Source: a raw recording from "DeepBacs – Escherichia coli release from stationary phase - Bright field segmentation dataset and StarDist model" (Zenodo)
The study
The authors collected bright-field images of live E. coli to train and test a StarDist network that outlines single cells. The deposit also holds seven live-cell time series from one multi-position acquisition; all share one condition, with no separate control.

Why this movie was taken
It is one of those seven fields, not chosen for any event. Wild-type MG1655 (CGSC #6300) cells from an overnight culture are imaged on release from stationary phase. Greyscale is transmitted light in one focal plane (100x 1.49 NA oil objective); there is no fluorescent marker. Single panel, 480 x 480 px, 0.106 µm per pixel by the authors' description (about 51 µm across; the file header says 0.158). 20 frames at a nominal 2 min interval, 0 to 38 min after imaging began. The delay since release, medium, mounting and temperature are unknown; no stimulus is recorded. The series was stabilised with StackReg and centre-cropped; contrast is fixed. Focus varies across the field and between frames, changing how dark or sharp cells look. The dark smudge at upper left and recurring specks are probably dirt in the optics.

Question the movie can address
What, if anything, changes in the size, shape, number or position of the cells over 38 min?

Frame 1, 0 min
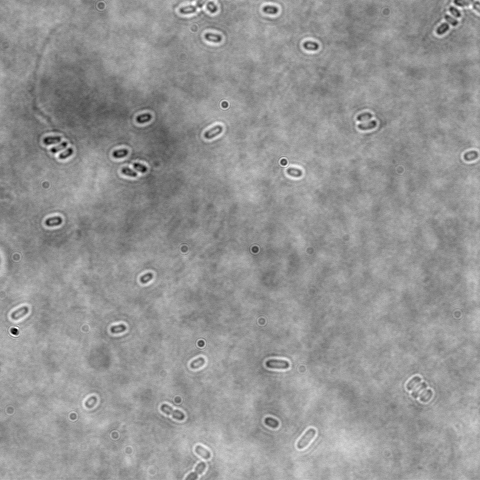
These are wild-type *E. coli* MG1655, each a rod in which cytoplasm and nucleoid sit inside a membrane, a peptidoglycan wall and an outer membrane. From other work, starved overnight cultures divide with little further growth, leaving short rods with RpoS-driven stress protection, compacted nucleoids and few active ribosomes. When nutrients return, cells rebuild ribosomes and metabolism during a lag. The MreB-guided elongation machinery then inserts wall along the sides, so rods lengthen at nearly constant width, and later FtsZ directs septation at midcell. The series asks how far individual cells get through this sequence in 38 min.

At the start, most of the roughly forty rods still look stationary-phase: stubby, about 1.5–2 µm long and just under 1 µm wide, though a few reach about 2.5 µm. Those longer cells may have kept more length at growth arrest or already begun elongating; one frame cannot tell. Somewhat under half the cells lie alone, while the rest form side-by-side pairs and trios or end-to-end chains. One end-to-end pair has a narrow waist, suggesting late division or sisters that have not separated. The side-by-side groups could be siblings, since sisters on agar commonly slide alongside each other after dividing (PMC2818839), or cells that settled together. Contrast comes from refraction and varies with focus, so it cannot report viability or metabolic state.

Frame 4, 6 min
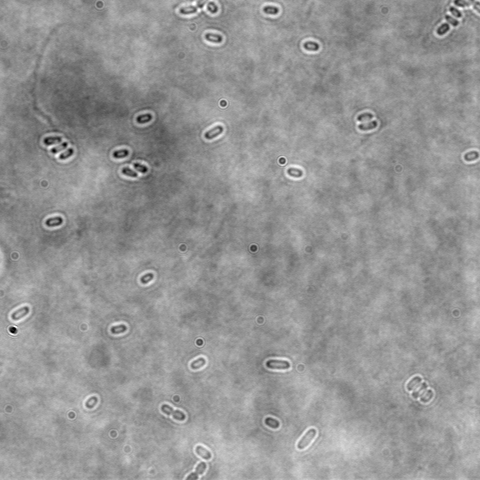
The cells are still in lag, or growing too slowly for six minutes to reveal it. Single rods keep their length and width to within 0.1 µm; on average they are longer by only about 0.02 µm, roughly 1%, a change that a slight focus shift could also give. A 2 µm cell doubling every 25 min would have gained roughly 0.35 µm by now, and one doubling hourly about 0.14 µm, so growth at either pace is unlikely, whereas a doubling time of several hours could not be told from arrest. Underneath, cells that have received nutrients are probably rebuilding ribosomes and metabolism before they add much wall, but bright field cannot distinguish this from continued dormancy.

No cell divides: the waisted end-to-end pair stays joined with no clear deepening of its constriction, so septation or sister separation has not visibly advanced. The side-by-side groups keep their arrangement, and no rod swims or turns, which suggests the cells are held in place by the mount; motility therefore cannot be judged here.

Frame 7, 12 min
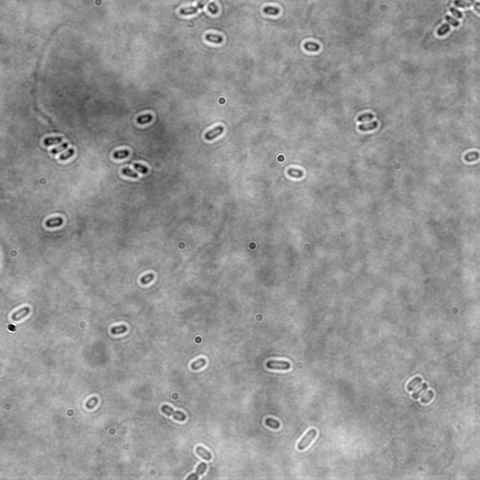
The cells have very probably begun to elongate, though slowly. The fifteen rods that lie free and clear of specks are on average about 2–3% longer than at 0 min, a gain of roughly 0.05 µm each. Nearly all lengthen by more than they widen, which favours added side wall over a focus change that would enlarge the whole outline. The pace corresponds to a doubling time of about 5–6 h, so sustained growth at hourly doubling or faster is excluded for these cells. The longest rods gain in proportion to their length, so nothing marks them as having started ahead of the rest.

If this is growth, MreB-guided wall insertion is probably running at a low rate while cells still restore ribosomes and precursor pools. The waisted pair stays joined without further narrowing, so its septum is probably stalled or its sisters are complete but still attached. The side-by-side groups keep their arrangement.

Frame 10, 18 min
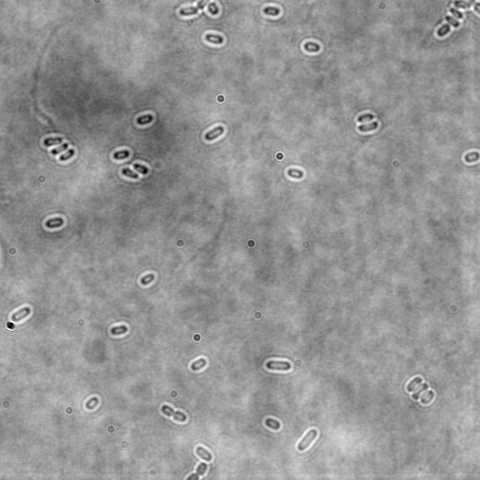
The cells keep elongating slowly, and the whole measurable population takes part. Every free-lying rod is now longer than at 0 min, by about 4% on average (0.06–0.09 µm), and length grows more than width, as expected when wall is inserted along the sides. The average pace so far is a doubling time of about 5 h, too slow to see by eye between neighbouring frames. In other work, cells transferred to a rich medium can enlarge without a measurable delay and well before they divide, a phase called lag2, in which ribosomal and metabolic genes are being switched on (PMC3918108). These cells probably sit in that growing part of the lag, although no marker here reports gene activity.

The waisted pair remains joined at the same depth, so septation has not visibly advanced. Cells in the side-by-side trios also lengthen, but they extend in parallel and keep their packing, so they do not yet force each other apart.

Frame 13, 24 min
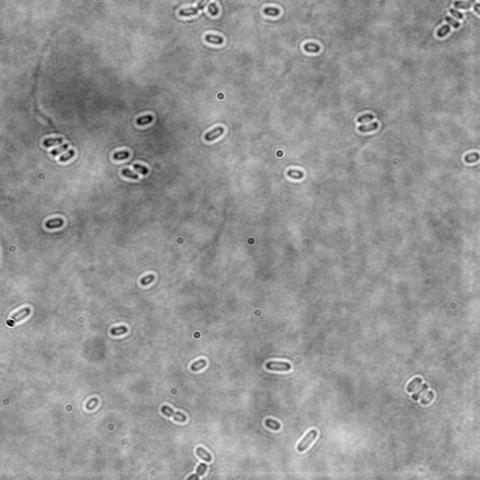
The cells go on elongating, now a little faster. The free-lying rods average 5.5–7% longer than at 0 min, and over the last twelve minutes they lengthened at a pace equal to doubling in about 4 h, against about 5–6 h during the first twelve. The gain again exceeds any widening and appears in short and long rods alike. A gradual rise in rate across the population is what would follow if ribosomes, precursors and active wall-synthesis complexes were still accumulating, though outlines alone cannot show which of these limits growth.

No rod divides. The waisted pair stays joined without a deeper constriction, and the trios keep their packing while their cells extend in parallel. The dark speck now overlapping one rod's pole shifts together with the other specks relative to the cells, so it is not polar growth or a budding structure.

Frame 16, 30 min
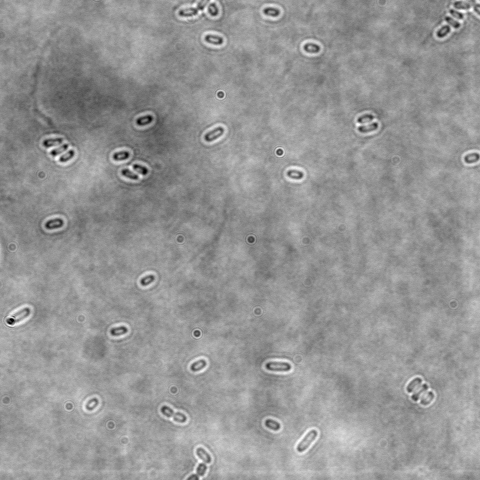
The cells are clearly out of arrest and still growing without dividing. The free-lying rods now average 8–9% longer than at 0 min, about 0.13–0.19 µm, and nearly all gained in these six minutes. In other work on MG1655, virtually all cells from a 12 h culture resume growth at once and speed up together over about an hour, whereas older cultures split into early, late and non-growing cells (PMC8858994). The uniform response here resembles the first case, although culture age and medium are unrecorded.

Growth has begun to move cells that touch end to end. In the chain at the lower margin, the outer cell swings by about 7° on its neighbour in this interval, while free-lying rods hardly turn. The waisted pair, still joined at the same depth, is more bent at its junction than at the start. Probably each cell lengthens against a partner or the mount and pivots at the contact. The trios keep their packing and angles.

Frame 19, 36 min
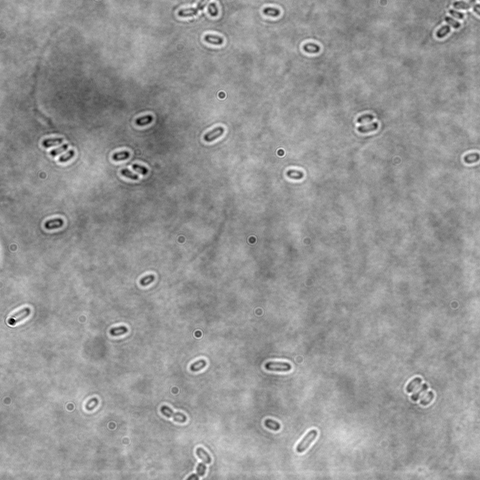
The cells elongate faster than at any earlier stage, and they do so as a population. The free-lying rods average 10–12% longer than at 0 min, and every one gained in these six minutes, by about 0.05 µm. That is a doubling time of roughly 2.5–3 h. The two longest rods have gone from about 2.4 and 2.5 µm to about 2.65 and 2.85 µm, but the short rods have gained a similar fraction, so the long ones look more active mainly because the same relative growth adds more length. MreB-guided wall insertion has therefore probably resumed in most or all of the cells.

Division has not followed. No new constriction is evident in the longest rods, and the waisted pair stays joined without a deeper constriction, though its halves have lengthened slightly and it remains bent. The chain at the lower margin keeps the new angle of its outer cell, and the side-by-side trios keep their packing as their cells lengthen in parallel.

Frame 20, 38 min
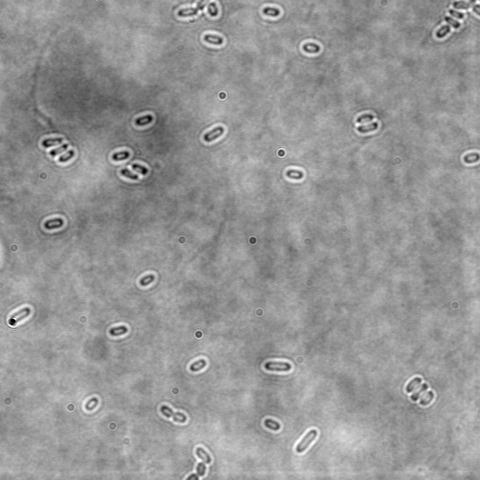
The cells end the series still elongating, with none dividing. Two minutes are too short to show much: a 3 µm cell doubling every 3 h would gain only about 0.02 µm. Over the whole 38 min the free-lying rods gained 11–12% on average and 8–14% individually, an average doubling time of about 4 h. The pace rose from doubling in 5 h or more at the start to somewhat under 3 h at the end. Since every one of these rods lengthened, continued dormancy or death does not explain this population; the cells are alive and have nutrients.

The waisted pair is still joined, and the trios keep their packing while their cells extend in parallel. Absence of division fits the stage: in other work, overnight cells placed in rich medium begin to enlarge within 0.5–1 h, but cell number rises only after 1.5–2 h (PMC13018629). Most cells are therefore probably accumulating mass ahead of their first division, perhaps with ribosome and wall-synthesis capacity still rising. Medium and temperature are unknown, so the slow pace cannot be assigned to one limit.

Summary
When nutrients return, starved *E. coli* rebuild ribosomes and metabolism. MreB-guided wall synthesis then lengthens the rod at nearly constant width, and FtsZ later directs division at midcell. That sequence is known from other work; bright field here shows only outlines.

At 0 min about forty rods lay still, many about 1.5–2 µm long. All of the fifteen free-lying rods that could be followed throughout then elongated. The gain was about 1% at 6 min, 4% at 18 min and 11–12% at 38 min, or 8–14% in individual cells. The two longest rods went from about 2.4 and 2.5 µm to about 2.65 and 2.85 µm. The pace rose from doubling in 5 h or more to somewhat under 3 h. Wall growth had therefore probably resumed across the population and was still speeding up.

No cell completed division. Cells that enlarge but do not yet divide are in the second part of the lag, called lag2 (PMC3918108).

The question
Size changes: every free-lying rod followed becomes longer, by about 0.2 µm on average. Rods in two sister fields lengthen by a similar 7–13%, including a field whose cells drift out of focus, so focus alone does not explain it. Number does not change: no cell divides, appears or is lost, apart from rods cut by the field edge. Shape changes slightly: rods become more elongated, the waisted pair bends but stays joined, and any widening (about 0.04–0.1 µm) could be partly focus. Position is essentially fixed. Free-lying cells share a small residual drift, while one cell in an end-to-end chain turns. Medium, temperature and time since release are unknown, so the cause of the slow pace stays open.

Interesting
First, growth resumes almost uniformly, and relative gain does not depend on starting length. MG1655 from a 12 h culture also resume together and accelerate over about an hour, whereas older cultures split into early, late and non-growing cells (PMC8858994). Confidence is high for uniform elongation and low for inferring culture age. Cultures of known age imaged in a defined medium would test it.

Second, cells joined end to end begin to pivot. In the chain at the lower margin the outer cell turns by about 10°, mostly between 24 and 30 min, and the bend of the waisted pair increases from about 6° to 16°. Lengthening against a partner or the mount could drive this, with sisters hinged by remaining wall or outer membrane. Confidence is high for the turning of the chain cell, moderate for the bend, and low for the cause. A membrane dye, FtsZ fluorescence and photobleaching of cytoplasmic GFP would show whether the waisted pair still shares cytoplasm.

Third, the middle cell of the trio near the field's right edge extends past its neighbours at both ends. That pattern fits elongation rather than sliding, and its neighbours also lengthen. Confidence is moderate, because outlines of touching cells are less exact.

